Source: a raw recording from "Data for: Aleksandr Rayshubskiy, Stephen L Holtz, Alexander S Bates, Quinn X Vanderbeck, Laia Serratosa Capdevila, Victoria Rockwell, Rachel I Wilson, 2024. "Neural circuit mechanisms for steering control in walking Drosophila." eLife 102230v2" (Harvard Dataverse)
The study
The authors examine the neural circuits that control steering in walking Drosophila. This deposit holds 177 volumetric two-photon trials of the central complex, from four experimental and four control flies. Pump puffs (presumably ATP) were apparently meant to activate P-EN1 neurons through the ATP-gated channel P2X2 while E-PG compass neurons were imaged.

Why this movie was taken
It is one control trial, in a living fly inferred to be tethered on a ball. Inferred genotype: GCaMP6f in E-PG neurons (60D05) and a P2X2 transgene without a P-EN1 driver. Top: green is channel 1 (inferred GCaMP6f), magenta the red detector (source unknown). Bottom: green dF/F of the same field, black-red-yellow-white for 0 to 1.0, relative to each pixel's 20th percentile. 250 frames, 0.2421 s each, 0 to 60.5 s. Inferred puffs at 7.7, 16.4, 22.8, 29.2, 35.9, 43.4, 48.7 and 55.2 s; substance, dose and site unrecorded. Each frame averages 3 volumes of 16 planes, so depths overlap; spatially smoothed, no motion correction, so brain movement can change dF/F. In dim recordings such as this fly's, scattered dF/F mottling is mostly noise. Neuropil, orientation and scale are not given; walking is not shown.

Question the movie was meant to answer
Does the green signal change over time or around the puffs in a control fly, and if so where?

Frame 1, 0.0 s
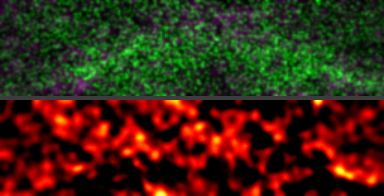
E-PG neurons are the fly's compass cells. In other work, each takes input in one wedge of the ring-shaped ellipsoid body and sends its axon to the protocerebral bridge and gall. Their activity forms a single bump that moves round the ellipsoid body as the fly turns and appears as two copies in the bridge (PMC5440168). P-EN1 neurons receive the heading signal in the bridge along with turning input and project back to the ellipsoid body with an offset, pushing the bump round. ATP would open P2X2 in P-EN1 cells and force such a shift, but this control should lack the channel there. A response locked to the puffs would therefore point to leaky expression, another effect of ATP, a mechanical or sensory effect, or brain movement; the compass may still move on its own as the fly turns.

Now, before the first puff, GCaMP6f reports weak calcium signal in a dome with a dark notch below it. This is probably the ellipsoid body seen obliquely: two flanks and a crest of the ring around its dark centre, with the rest cut off by the field. A bump would then be one bright sector needing no partner, and it could hide in the missing part. None can be identified: dF/F patches are as common off the ring as on it, as expected from noise. One elongated patch follows a thin process leaving one flank, probably an axon tract toward the gall. A tract slightly displaced from its usual position would look the same.

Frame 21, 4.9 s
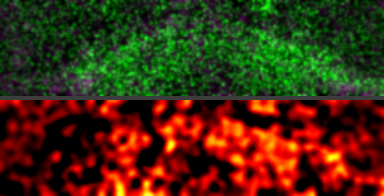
E-PG neurons probably bring the compass bump into view without any puff. From about 3 s GCaMP6f rises on the outer part of the flank that bears the thin extension, to nearly 20% above its own baseline by 3.4 s. The peak then climbs that flank, and by 4.6 to 4.9 s it is strongest close to the crest. The opposite flank stays near baseline. One broad sector of raised calcium, travelling along the ring over about 2 s, is what the ellipsoid body should show as P-EN1 input moves the bump during a turn, although walking is not recorded here.

The rise lasts many frames, is present in raw GCaMP6f and remains after the small tissue shift is allowed for, and the red detector does not brighten in the same place. Noise or brain movement alone therefore explains it poorly. The bump probably came from the unseen part of the ring, since it appears first at the edge of the field.

The patch on the thin extension to about 1.7 s is different. The tract's own brightness barely changes while its position shifts, so its dF/F there mainly reports displacement.

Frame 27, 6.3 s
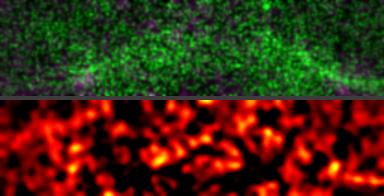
The E-PG bump reaches its peak just on the extension side of the ring's crest and then fades, so this spontaneous episode lasts about 3 s in all. GCaMP6f in that wedge is about 25% above baseline at 5.1 to 5.3 s, while the outer flank, where the rise began, is already falling. The centre of activity therefore keeps moving toward the crest until about 5.8 s, when the whole episode is weakening; by 6.1 s it is close to background.

The bump does not clearly continue onto the opposite flank, which brightens by only about 10% at most and briefly. To leave the field along the ring it would have to cross one of the two visible flanks, so E-PG firing probably weakened or spread out instead. The compass may keep its heading at an amplitude too low to see here. GCaMP6f decays within about a second, so a fall this quick is within its reach.

The thin extension still shows raised dF/F along one edge. The tract remains off its usual position while its peak brightness is steady, so this is mainly displacement and not a sign of calcium held in the axons.

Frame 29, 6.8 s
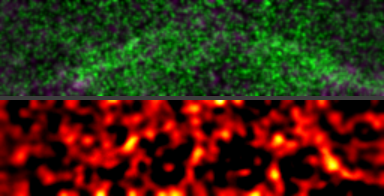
E-PG neurons show no new calcium event here. With the first puff still about a second away, every visible part of the ring is back near its baseline, so the compass bump is either too weak to see or in the part of the ellipsoid body outside the field.

The thin extension stays raised in dF/F at 6.6 s and peaks where it joins the flank at 6.8 s. Calcium rising in one stretch of axon and falling in another could do this, but displacement is the better explanation: the tract's peak brightness is steady while it still lies a little away from its usual position. Patches elsewhere in the ring do not persist in place, so they are mostly noise and not activity passing between wedges.

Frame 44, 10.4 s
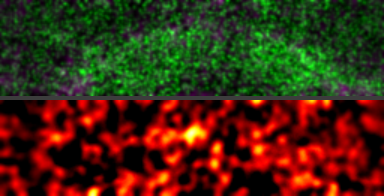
The first puff, inferred at 7.7 s, brings no clear compass response. Over the next 2 s no visible wedge of the E-PG ring changes by more than about 4% from the 2 s before, far less than the 25% of the spontaneous bump at 5 s. If P-EN1 cells lack P2X2, as intended here, ATP should not drive them to push the compass, and this single puff is consistent with that. No bump is visible just beforehand, though, so a small shift, or one in the hidden part of the ring, could go undetected.

The thin extension's dF/F was already raised before the puff, is still strong at 8.0 s, and is weak by 9.2 s. The tract settles closer to its usual position over these seconds while its brightness hardly changes, so the fall reports tissue moving and not calcium leaving the axons.

Patches along the opposite flank at 8.7 to 9.2 s keep changing shape. The compact peak near the crest at 10.4 s, late after the puff, is little more than noise when its wedge is averaged over a second.

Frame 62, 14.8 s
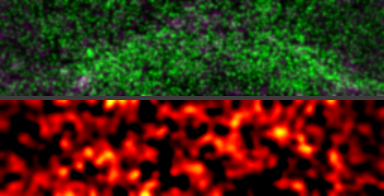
E-PG neurons show no sustained calcium rise and no bump over these 4 s, so the compass stays unreadable as the second puff (16.4 s) approaches. The peak near the crest is gone by 11.9 s. GCaMP6f dF/F is strong near the crest again at 12.6 s, then breaks into weaker, shifting patches. Patches also recur on the inner part of the extension-bearing flank, but they change position and raw GCaMP6f does not follow.

Averaged over a wedge and a second, no part of the visible ring stays raised as the bump did at 3 to 6 s, so these flares are mostly noise. The tissue is nearly still in the plane of the image, which makes sideways movement an unlikely source. The bump may be too weak to see, as when E-PG drive is low, or may sit in the part of the ellipsoid body outside the field.

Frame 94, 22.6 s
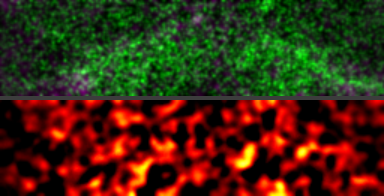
E-PG neurons show no calcium response to the second puff (inferred at 16.4 s). Over the following 2 s every visible wedge of the ring stays within about 4% of its level before the puff. The sharp GCaMP6f dF/F peak on the opposite flank at 17.5 s lasts about one frame and nearly vanishes when its wedge is averaged over a second, so it is noise or too brief to interpret. As in a control whose P-EN1 cells should lack P2X2, nothing indicates a driven compass.

The peaks on the inner extension-bearing flank at 21.4 and 22.6 s do not mark a lasting episode. They fall in neighbouring wedges, not the same one, and neither wedge stays up between them. A compass bump should hold a broad sector for several frames, as it did at 3 to 6 s. The ring therefore has no readable bump as the third puff (22.8 s) approaches.

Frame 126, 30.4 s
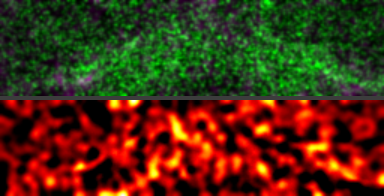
E-PG neurons show no sustained response to the third puff (inferred at 22.8 s): the wedges change by at most about 7% in either direction, without a consistent location. A strong GCaMP6f dF/F peak near the crest at 27.7 s is gone by 29.2 s and hardly registers when averaged over a second.

About 1 s after the fourth puff (inferred at 29.2 s), E-PG calcium begins to rise across the crest of the ring. At the crest GCaMP6f is about 15% above its baseline by 30.4 s, with weaker rises on both flanks. Several neighbouring wedges rise together and stay up for several frames, unlike the isolated flares before. This may be the compass bump returning to strength.

The timing allows a puff effect, but the first three puffs gave none and a similar rise came before any puff, so a spontaneous change with the fly's movement is at least as likely. The tissue has hardly shifted, and its in-plane movement would not brighten a whole stretch of the ring.

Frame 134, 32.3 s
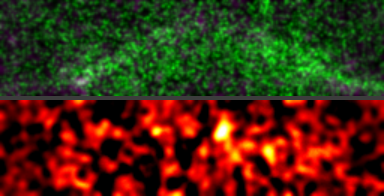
E-PG neurons now show the clearest bump of the recording so far. The rise that began at the crest spreads down the flank bearing the extension from about 31 s, and by 32.1 s that whole side of the visible ring averages about 17% above its baseline, with about 22% in the wedge just beside the crest. The opposite flank falls back to only about 4%. A broad sector on one side and little on the other is what a single ellipsoid-body bump should look like, and its spread from crest to flank may be the bump moving as the fly turns.

The GCaMP6f patches flicker from frame to frame because the recording is dim, but the sector stays raised throughout. The tissue is nearly still, the red signal over the ring does not brighten, and regions off the ring do not rise, so calcium is the better explanation.

The start about 1 s after the fourth puff remains ambiguous. None of the three earlier puffs did this, and the bump at 3 to 6 s needed no puff, which favours ongoing compass activity over ATP acting through leaky P2X2.

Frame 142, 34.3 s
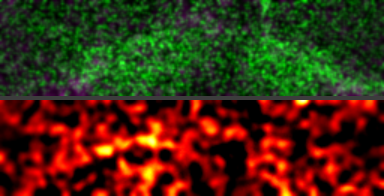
The E-PG bump persists for about 2 s more and contracts toward the crest. GCaMP6f stays about 20% above baseline in the wedge just on the extension side of the crest from 32.3 to 33.5 s, while the outer part of that flank falls to within a few per cent of baseline by about 33.3 s. The centre of activity thus shifts back toward the crest, the way it came. The bump may be turning back with the fly's heading, or its outer edge may simply have stopped firing first.

By 34.0 s the strongest part has dropped sharply, leaving a weak rise of 10 to 15% around the crest at 34.3 s. The fall takes about a second, which fits GCaMP6f decaying after E-PG firing weakens. The inner part of the opposite flank also brightens a little at 34.3 s; the bump could be passing over the crest, but this remnant is near the noise.

The bump faded well after the fourth puff and before the fifth (35.9 s), at a moment when no puff was given, so its end at least needs no external cause.

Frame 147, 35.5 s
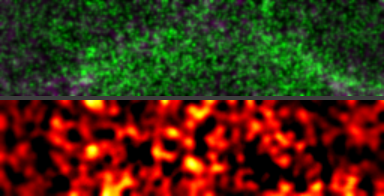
The last of the E-PG bump disappears before the fifth puff (35.9 s). The extension-bearing flank is back near its baseline by about 35 s. A faint excess of no more than about 10% remains near the crest and on the inner part of the opposite flank, where GCaMP6f dF/F forms a compact peak at 35.0 s and only a weak remnant at 35.2 s. The bump could have drifted past the crest onto that flank as it weakened, but an excess this small is close to the noise and does not hold one position.

No separate episode on the opposite flank is therefore established. By 35.5 s dF/F is scattered on and off the ring, giving a noisy baseline without a readable bump for the coming puff.

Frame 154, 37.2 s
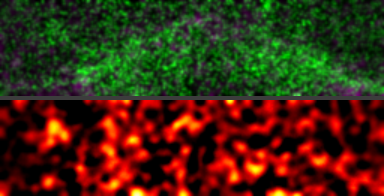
E-PG neurons show no calcium response in the first 1.3 s or so after the fifth puff (inferred at 35.9 s). The visible ring changes little from its level before the puff, with a slight fall in several wedges and no sustained rise. The start of a bump about 1 s after the fourth puff is thus not repeated, which weakens the case for a puff having caused it.

At 36.4 s compact GCaMP6f dF/F peaks appear on both flanks, but both are gone by 36.7 s. A single ellipsoid-body bump should not occupy two distant places at once, and neither wedge stays up when averaged over a second, so coinciding noise is the likely reading.

The crest is dimmer in dF/F from 36.7 s, which largely returns it to baseline after the earlier bump. Later peaks on the extension-bearing flank move between frames, so nothing shows a bump being pushed, as expected if P-EN1 cells lack P2X2.

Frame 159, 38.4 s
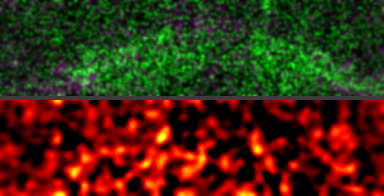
E-PG neurons still show no sustained calcium response by about 2.5 s after the fifth puff, which makes a delayed effect in this control less likely. A strong GCaMP6f dF/F peak on the opposite flank at 37.4 s is gone by 37.7 s, and later peaks on both flanks change place almost every frame.

At 38.4 s small peaks again appear on both flanks, as at 36.4 s, with none of the frames between holding a pair. One ellipsoid-body bump should fill a single broad sector for several frames. Averaged over a wedge and a second, each of these places is at baseline, so chance flicker explains them better than compass activity.

The compass is therefore unreadable here: either the bump is weak, as E-PG activity may be when the fly is not turning much, or it lies in the hidden part of the ring.

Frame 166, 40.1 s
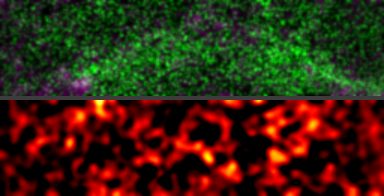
E-PG neurons show no sustained calcium response by about 4 s after the fifth puff. The peaks at 38.4 s do not last. On the opposite flank GCaMP6f dF/F peaks at nearly the same place at 38.9 and 39.6 s, but not between or from 39.8 s, and the wedge as a whole stays near baseline, so clustered noise is the likely source. Several patches on the inner extension-bearing flank at 40.1 s are likewise no larger than flicker once averaged.

The tissue begins to move slowly instead. The thin extension, probably the tract of E-PG axons toward the gall, slides toward the lower edge of the field from about 38 s at steady brightness. It looks crisp without a matching dF/F rise because it is only starting to leave its usual position, so changes along its edges from here on need to be read with this drift in mind.

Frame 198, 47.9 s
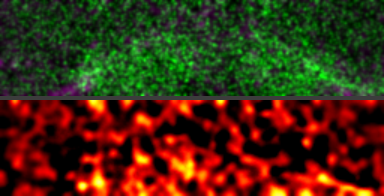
The E-PG ring shows no response to the sixth puff (inferred at 43.4 s): over the following 2 s its wedges change by 2% upward at most and 7% downward, and no bump appears. The brightening along the thin extension, strong at 42.8 s and still present at 47.9 s, is the most obvious change here, but it is probably not calcium.

The tract slides steadily toward the lower edge of the field. Its peak brightness stays the same to within a few per cent, while GCaMP6f dF/F rises in the strip it moves into and falls in the strip it leaves, which is the dark band just above it. Axons holding more calcium should instead become brighter themselves. The drift began well before the puff, so it is a slow movement of the brain or the preparation and not a push from the pipette.

The small rise at the outermost part of the neighbouring flank around 47 to 48 s lies next to this moving tract and may share its cause. Peaks on the opposite side of the crest at 45.2 and 47.9 s do not persist, so no bump is established.

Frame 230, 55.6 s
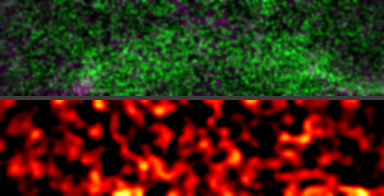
E-PG neurons show no rise after the seventh puff (inferred at 48.7 s). The visible ring instead dims by about 5% over the next 2 s, most clearly at about 49.1 to 49.7 s. Tissue off the ring dims by a similar amount, so a small change of depth explains this better than E-PG axons falling silent together, and no other puff gave so large a fall.

The thin extension's dF/F is present at 49.1 s, reduced at 50.5 s, and strongest in this stretch at 53.0 to 54.4 s. The tract now lies at its furthest from where it started, near 53 to 54 s, and its own brightness is still unchanged. The signal therefore mainly tracks the slow drift and its wobble and not calcium in the axons; it also began long before the puff.

Patches on the opposite side of the crest until 50.5 s and on the inner extension-bearing flank at 54.4 s are within the noise. The ring has no readable bump as the eighth puff (55.2 s) arrives, and 0.4 s afterward is too early to judge a response.

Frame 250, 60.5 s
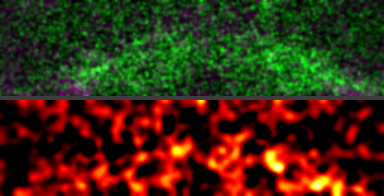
E-PG neurons show no prompt calcium response to the eighth puff (inferred at 55.2 s), but a sector of the ring lights up later. From about 57.4 s, some 2 s after the puff, GCaMP6f rises on the outer part of the extension-bearing flank, to 15 to 20% above baseline, and weaker rises reach toward the crest. The outer flank remains raised and is strongest, at about 25%, when the recording ends, while the opposite flank stays within a few per cent. This is where the bump at 3 s first appeared, so the compass may again be entering view from the hidden part of the ring. This time it does not climb to the crest before the end.

This event is less secure than the two before it. The tissue is still displaced toward the lower edge, and the red signal over the same flank is slightly raised too, so movement may add to it. The bright strip along the thin extension, with a dark band above, is displacement as before.

Across eight puffs, no response recurs at a fixed delay or place, as expected without P2X2 in P-EN1 cells. Small shifts of a bump too weak to see, or outside the field, cannot be excluded.

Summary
E-PG neurons are the fly's compass: in other work their activity forms a single bump in the ring-shaped ellipsoid body, with two copies in the protocerebral bridge, and P-EN1 cells push it round as the fly turns (PMC5440168). Here GCaMP6f reports weak calcium in a dome around a dark notch, probably part of the ellipsoid body seen obliquely, with the rest outside the field. A bump-like sector, 15 to 25% above baseline, appeared three times, always on the flank bearing a thin axon tract. From about 3 to 6 s it entered at the outer flank, climbed toward the crest and faded. From about 30.3 to 34.3 s it rose at the crest, spread down that flank and withdrew to the crest. From about 57.4 s to the end it stayed mainly on the outer flank. Between these episodes no bump could be read. The slow brightening along the tract (about 42 to 55 s) is mainly displacement: the tract moved toward the lower edge of the field at steady brightness.

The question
Yes, the signal changes over time, but not reliably around the puffs. Averaged over eight inferred puffs, no wedge of the visible ring changes by more than about 1% in the following 2 s. The first bump preceded every puff. The second began about 1 s after the fourth puff and the third about 2 s after the eighth, but the other six puffs were followed by no such rise, so chance or behaviour explains these better than a driven response. In an experimental trial of the same deposit, with P2X2 inferred in P-EN1 cells, E-PG calcium rose strongly on one part of the ring on average after its puffs. The contrast fits a control lacking P2X2 in P-EN1 cells, but does not prove it: puff times are inferred, delivery is unrecorded, and part of the ring is unseen.

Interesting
1. The bump travels from the outer flank to the crest within about 2 s (3 to 5 s), before any puff. This probably follows a turn, driven by the fly's own P-EN1 cells. Confidence is moderate that it is compass activity, and low for the cause. Comparing bump position with ball rotation would test it.

2. The bump is visible for only about 10 of 60 s. It may weaken when the fly stops walking, or sit in the hidden part of the ring. Confidence is low for either. Imaging the whole ring with walking recorded would separate them.

3. The second bump starts about 1 s after the fourth puff. A puff could startle the fly into turning, moving the compass without P2X2. Confidence is low, since no other puff repeats it at that delay. Sham puffs with ball tracking would show whether puffs provoke turns.

